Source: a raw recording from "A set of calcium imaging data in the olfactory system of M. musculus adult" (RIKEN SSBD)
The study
In vivo two-photon GCaMP imaging of the adult mouse olfactory system (sensory neuron cell bodies, their axon terminals in glomeruli, and mitral/tufted cells), comparing activity during nasal airflow (natural breathing, artificial sniffing or continuous flow) and during odors at several dilutions.

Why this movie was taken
It is one of a series pairing benzaldehyde or valeraldehyde (1:100) with periodic or continuous airflow. Here: benzaldehyde, one artificial sniff per 0.6 s; odor, dilution and airflow are inferred from file labels (airflow also from the signals). GCaMP (variant not recorded; brighter when calcium rises) is in mitral/tufted cells, probably dendrites in glomeruli. Both panels show the same 509 x 24 µm strip, 0.66 µm per pixel. Top: fluorescence. Bottom: dF/F against the 47-52 s mean, blurred by 4 µm: black no change, red +30%, yellow +80%, white +150% or more, blue -25%, cyan -50%. 207 frames, 0.106 s apart, each averaging 3 scans, cover 47.0-68.8 s of a 76 s recording. Stimulus times are not recorded; onset near 54 s is inferred from other trials sampled in the series. No motion or bleaching correction, so tissue shifts can mimic signal changes.

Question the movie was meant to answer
Does mitral/tufted calcium signal change along the strip during periodic airflow and odor, and if so where, when and in which direction?

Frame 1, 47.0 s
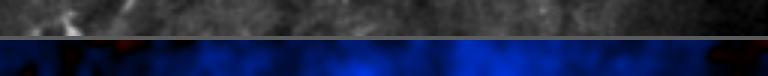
The mitral and tufted cells filmed here are the olfactory bulb's output neurons. In the mouse, each typically sends one apical dendrite into a single glomerulus, where its tuft receives glutamate from the axons of sensory neurons that share one odorant receptor. Periglomerular and other interneurons shape that drive through inhibition. Depolarization and firing admit calcium, which brightens GCaMP. The mottled, diffuse fluorescence with a few brighter strands fits dendritic neuropil spanning perhaps several glomeruli, though this narrow strip does not reveal their borders or cell identities.

Sensory neurons can respond to airflow itself as well as to odor, partly because they are mechanosensitive [PMC5179112], so an artificial sniff every 0.6 s can impose a rhythm on the bulb before any odor arrives. The experiment asks how benzaldehyde changes that rhythm: adding excitation, suppressing activity, or doing both in different glomeruli.

Odor is presumably still absent. Calcium signal now sits below the 47-52 s mean along most of the strip, by about 15-20% at the deepest places at and just past the middle, and close to the mean at both ends. Because that mean includes sniff-driven peaks, the dendrites are probably in a trough between sniffs rather than actively suppressed. One frame cannot establish this; a return within 0.6 s would support it.

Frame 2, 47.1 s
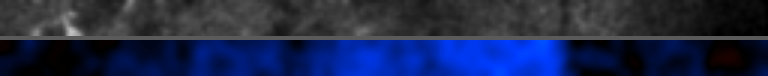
The mitral/tufted dendrites are no longer falling together. In a stretch just past the middle of the strip, calcium signal drops further, to about a quarter or slightly more below the mean. The neighbouring stretch beyond it rises from a shallow dip to near the mean. The step between them is abrupt, and the low stretch next to it spans roughly 80-90 µm, about the width of one mouse glomerulus. The step may therefore be a glomerular border, with tufts on either side receiving sniff-driven input at different times or strengths.

The continuing fall fits calcium being cleared after the previous sniff, since GCaMP decays over hundreds of milliseconds, though phasic inhibition could contribute. The tissue texture also shifts slightly between these frames, so movement could sharpen the step. If it is a true border, it should recur at the same place over later sniffs.

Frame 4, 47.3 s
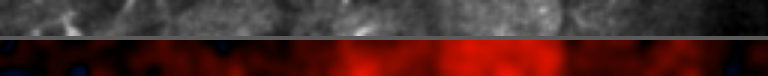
A new burst of excitation has reached the mitral/tufted dendrites, most likely driven by the next sniff. In the 80-90 µm stretch just past the middle, calcium signal climbs from about a quarter below the mean to near it within one frame, then to roughly a quarter above it by 47.3 s. This fast return supports the earlier reading of a trough between sniffs. Sensory axons probably release glutamate onto the tufts together, and the resulting depolarization opens calcium channels.

The stretch most depressed before now rises most, and its far edge stays in place, beside a dark gap in the neuropil. That strengthens the case for a glomerular border; movement alone would not readily brighten one whole compartment. The neighbour across the gap was already near the mean and rises only slightly, suggesting weaker and perhaps earlier drive. A smaller patch nearer the middle also rises strongly, while the end with bright strands barely changes. Airflow alone therefore appears to engage these dendrites unequally.

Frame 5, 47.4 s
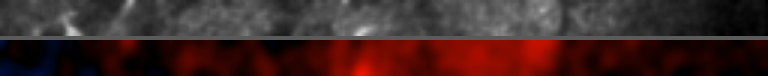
The sniff-driven burst has probably just peaked, and calcium is starting to clear from the most strongly driven dendrites. In the 80-90 µm stretch just past the middle, the signal eases from roughly a quarter above the mean to about a fifth, much less change than on the way up. One step is too little to judge the shape of the decay, because frames 0.1 s apart sample a 0.6 s cycle only about six times; the small drop may simply mean that the true peak lay between two frames. Calcium extrusion and slow release of calcium from GCaMP would set how fast the signal then falls.

The smaller patch nearer the middle stays high, at about 16% above the mean, but a difference of one frame is too small to show that its tufts are driven later or longer. Across the dark gap, the weakly driven neighbour is already sinking toward the mean, and the end with bright strands dips just below it. These changes are close to frame-to-frame flicker. The active stretch still ends near the gap, a few micrometres nearer the middle, more likely tissue shift than a moving border.

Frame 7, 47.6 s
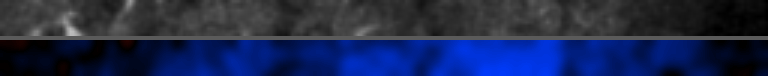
The mitral/tufted dendrites have emptied out between sniffs. In the most strongly driven stretch, calcium signal falls from about a fifth above the mean to just around or below it within one frame, then to about a fifth below. That is nearly as fast as the rise, so the cycle is close to symmetric. Glutamate release has probably stopped and calcium is being extruded; feedback inhibition from periglomerular or granule cells may help end firing. Such a quick drop needs a fast GCaMP, or some help from tissue movement in depth.

The new trough comes about 0.5 s after the one at 47.1 s, close to the 0.6 s sniff interval, and its deepest part again ends at the dark gap. This recurrence supports a glomerular border. The patch nearer the middle and the neighbour across the gap dip less, and the end with bright strands stays near the mean, so the dendrites that swing up most also swing down most.

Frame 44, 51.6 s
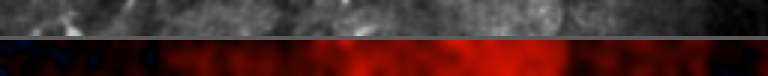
The mitral/tufted dendrites are still following the airflow rhythm about four seconds later, with little sign of adaptation or a new sustained response. In the most strongly driven stretch, calcium signal completes a cycle every 0.60 s, matching the sniff interval. It still swings roughly a quarter above and below the mean, so input and clearance are probably balanced from one sniff to the next.

The sharp edge recurs at the dark gap, as expected of a glomerular border. The neighbour beyond it swings less, about a tenth either way, and runs slightly ahead, by about 0.05 s on average over repeated sniffs. At 51.7 s it has already fallen to the mean while the driven stretch is just above it; at 51.3 s it was back at the mean while that stretch was still low. This supports the earlier suggestion of earlier drive, perhaps through sensory axons with different latency or stronger local inhibition, although the lead is shorter than one frame. Tissue texture stays in place except for a brief jolt of a micrometre or two near 50.1 s, which produces patchy false changes among the bright strands. Movement is therefore an unlikely main cause of the rhythm.

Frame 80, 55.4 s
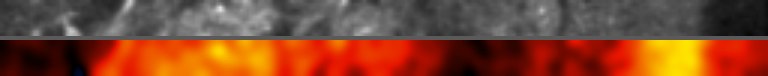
Benzaldehyde has probably now reached the nose, and the mitral/tufted dendrites answer with a burst far larger than airflow alone produced. At 54.7 s they are still in an ordinary between-sniff trough. Calcium then rises first near the middle and just across the dark gap, becoming widespread by 54.9 s and peaking around 55.0 s. Texture stays in place, so this is real signal.

The ranking changes. An 80-90 µm stretch between the middle and the strand-rich end, modest before, exceeds 150% above the mean over much of its width; the airflow-driven stretch reaches only about 50-60%, and the strand-rich end barely responds. Sensory axons tuned to benzaldehyde probably add glutamate selectively.

Decay differs too. By 55.4 s, in the first trough after this burst, the airflow-driven stretch is near the mean, while the new stretch remains roughly 50% above. Beyond the gap, the nearer tissue rises early and has fallen to about 20%, but a farther band rises later and stays above 70%. That "neighbour" is therefore probably two units, not one. In this first cycle the farther unit receives more prolonged excitation or weaker inhibition.

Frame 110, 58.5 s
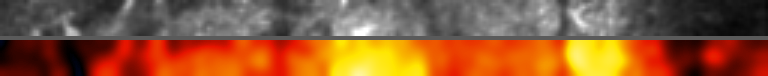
Benzaldehyde's first burst has given way to a sniff-locked pattern, with each glomerulus-like unit settling differently. The middle patch and the tissue just past the dark gap now dominate. From 55.6 s they peak with every sniff, at about 110% and 120-130% above the mean, with little sign of adaptation. In the trough at 58.4 s they stay roughly 20-25% above the mean, so calcium is not fully cleared before new glutamate arrives.

The airflow-driven stretch instead swings from about +60% to slightly below the mean. It also empties first, consistent with brisk drive cut short by inhibition. The early leader toward the strand-rich end loses most of its response after its first burst: it gives no more than about 40% with the second odor sniff and sinks to about 10% by 56.0 s. Its sniff peaks then rebuild from about 50% to 70%. Its adaptation is therefore fast but partial, and some of the lost drive returns while odor continues.

The farthest band fades more steadily. Its sniff peaks shrink from about 90% at 55.6 s to about 30% at 58.1 s, and it now empties to the mean between sniffs. Sensory adaptation or slowly building inhibition could explain this; an orderly decline that stays locked to the sniff fits a local depth shift less well. Its prolonged excitation was thus confined to the first odor sniffs, whereas the nearer unit keeps responding.

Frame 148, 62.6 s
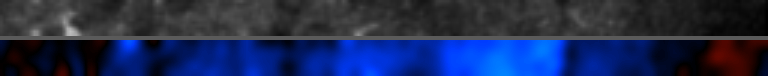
The mitral/tufted dendrites have gone from odor excitation to suppression, and for about a second they almost stopped following the airflow. Odor-driven peaks continue unchanged in most units until 60.4 s. The next peak, due near 61.0 s, never comes: calcium instead falls below the mean across most units by about 61.1 s. Benzaldehyde has probably ended, although adaptation or inhibition during continued odor could look similar.

The airflow-driven stretch empties to about 40-45% below the mean from 61.3 to 62.0 s, well under its pre-odor troughs of roughly a quarter below. Its only modulation there is a bump of under 10% at 61.7 s. At 62.3 s a clear sniff response returns, to just below the mean, and the next trough at 62.6 s is already shallower, near 30% below. Weakened release from sensory axons, lasting inhibition or after-hyperpolarization could each explain the silent interval. In other bulb recordings, suppressed mitral/tufted calcium was nearly always accompanied by reduced glutamate input [PMC8059884], which favours the first.

The middle patch drops from peaks of about 110% to about 30% below the mean, then peaks only at the mean at 62.3 s. The unit just past the dark gap recovers best, slightly earlier, but only to 5-10% above on average. The farthest band has no clear sniff response yet. The strand-rich end stays near the mean and texture moves only a micrometre or two, so uniform bleaching or lateral movement is unlikely to explain the drop, though a local depth shift remains possible.

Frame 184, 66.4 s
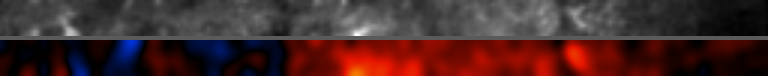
The mitral/tufted dendrites recover from the suppression sniff by sniff and again respond strongly. In the airflow-driven stretch, calcium peaks climb from about the mean at 62.3 s to 14% above it at 62.9 s, 27% at 63.5 s and 35-40% from 64.7 s. Its troughs return to about a fifth to a quarter below the mean, near the pre-odor level, but its peaks exceed the earlier quarter. Slow inhibition has probably lifted and sensory release recovered, perhaps with some rebound excitability. Such a reversal rules out bleaching as the cause of the earlier drop.

The middle patch peaks higher, at about 45-55%, and empties only to around or just below the mean. The tissue toward the strand-rich end that led the first odor burst recovers least: it peaks only at the mean and still dips about 12-13% below it. Recovery is therefore uneven.

The farthest band regains a rhythm from about 63.7 s, but with altered timing. Its peaks, growing to 20-25% above the mean, come as its neighbours empty, about 0.2 s after the driven stretch. Before odor it peaked together with them or slightly ahead, so a fixed longer sensory latency does not explain the delay. Inhibition timed by the neighbours' firing, or loss of an early input that leaves a later one, fits better; both are guesses.

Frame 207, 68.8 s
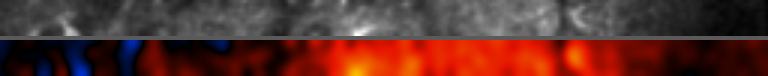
The mitral/tufted dendrites are holding the recovered, airflow-locked rhythm, with sniff peaks still higher than before odor. In the airflow-driven stretch, calcium peaks a little over 40% above the mean at 68.3 s, empties to about 15% below by 68.6 s and is high again by 68.8 s. The floor is now somewhat above its pre-odor level of about a quarter below, so the swing from trough to peak has grown only from about 50 to 60 points. Both a larger sniff-evoked response and slightly higher calcium between sniffs contribute. The middle patch has gained more, swinging about 56 points against 33 before odor. Stronger release or excitability could cause this, though a change in airflow or brain state could also contribute.

The farthest band again peaks late, about 30-35% above the mean at 68.5 s, and stays high while its neighbours empty. This repeat against a stable tissue edge makes movement less likely; delayed release from inhibition fits, since the delay was absent before odor. The unit just past the dark gap leads slightly, already rising at 68.7 s.

The stretch that led the first odor burst follows airflow with a swing of about 8% either way, small but much as before odor. It therefore shows no lasting gain, unlike the middle patch and the driven stretch.

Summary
Mitral/tufted dendrites receive glutamate from sensory axons, and local inhibition shapes their response. From 47.0 to 54.7 s, airflow alone drove calcium up and down every 0.6 s. The swing was strongest, roughly a quarter above and below the mean, in an 80-90 µm stretch ending at a dark gap, probably a glomerular border. In a continuous-airflow recording of the same strip this rhythm is absent before odor, which ties it to the sniffs.

Around 54.8-55.0 s, presumably when benzaldehyde arrived, excitation spread widely. A more weakly airflow-driven stretch toward the strand-rich end exceeded 150%, lost most of its response within about a second, then partly rebuilt to sniff peaks of 70-75% by 60 s. The middle patch and the unit just past the gap kept peaks of about 110-130% throughout, while the farthest band faded from about 90% to 20%. All collapsed around 61 s, so odor drive probably lasted about 6 s.

Most units then fell below the mean. The airflow-driven stretch reached about -45% between 61.3 and 62.0 s, and sniff-locking almost vanished until 62.3 s. Sniff responses regrew over the next few cycles. By 66-69 s that stretch peaked at about 40%, above its pre-odor level, as input or excitability probably recovered beyond baseline.

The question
Yes, calcium changes along the strip in both directions. Airflow alone raises and lowers it, most strongly just past the middle (troughs 47.1 and 47.6 s; peaks 47.3 and 51.6 s). During the presumed odor, calcium rises from about 54.8 to 61 s, most strongly between the middle and the strand-rich end at first, then in the middle patch and just past the gap (58.0 s). Afterwards it falls below the mean, deepest in the airflow-driven stretch (61.3-62.0 s), then recovers sniff by sniff (62.3 to 64.7 s) and overshoots (68.3 s).

The movie answers clearly that, where and in which direction signal changes, but only partly why. Odor timing is inferred. The main pattern recurs in a second benzaldehyde trial, but glomerular borders and depth shifts are unverified.

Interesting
1. Airflow and odor rank units differently: the first odor leader swings only about 10% with airflow, while the stretch that follows airflow best has the smallest sustained peaks, relative to baseline, of the middle and near-gap group. Glomeruli may differ independently in mechanosensitivity and odor tuning. I am fairly confident of the pattern, less so of the cause, because that stretch is measured against a mean already raised by sniffing; with continuous airflow its odor peaks reach about 115%. Imaging sensory axon terminals in the same glomeruli, with varied airflow pressure and odors, would test it.

2. Post-odor suppression is deepest in the airflow-driven stretch, and later sniff peaks exceed pre-odor ones. With continuous airflow the dip still occurs but is similar across the main units (about -30%), with no overshoot. The extra depth may therefore be lost sniff-driven calcium, and the overshoot is seen only where sniff pulses continue. Reduced glutamate release, inhibition or brain state could explain the silent second; elsewhere suppressed mitral/tufted calcium nearly always came with reduced glutamate [PMC8059884]. The change is clear, the mechanism a guess. Odor-free control trials, glutamate imaging and local GABA receptor block would help separate these.

3. The farthest band changes its timing. Before odor it peaks with its neighbours or slightly ahead; after odor it peaks about 0.2 s after the driven stretch (66.0 and 68.5 s). The second benzaldehyde trial shows a similar delay, but a valeraldehyde trial does not, so it may be odor-specific. A fixed sensory latency does not fit; newly timed inhibition or loss of an early input might. I am fairly confident of the shift, although this tissue is dim. Faster, motion-corrected imaging over repeated trials could test it.

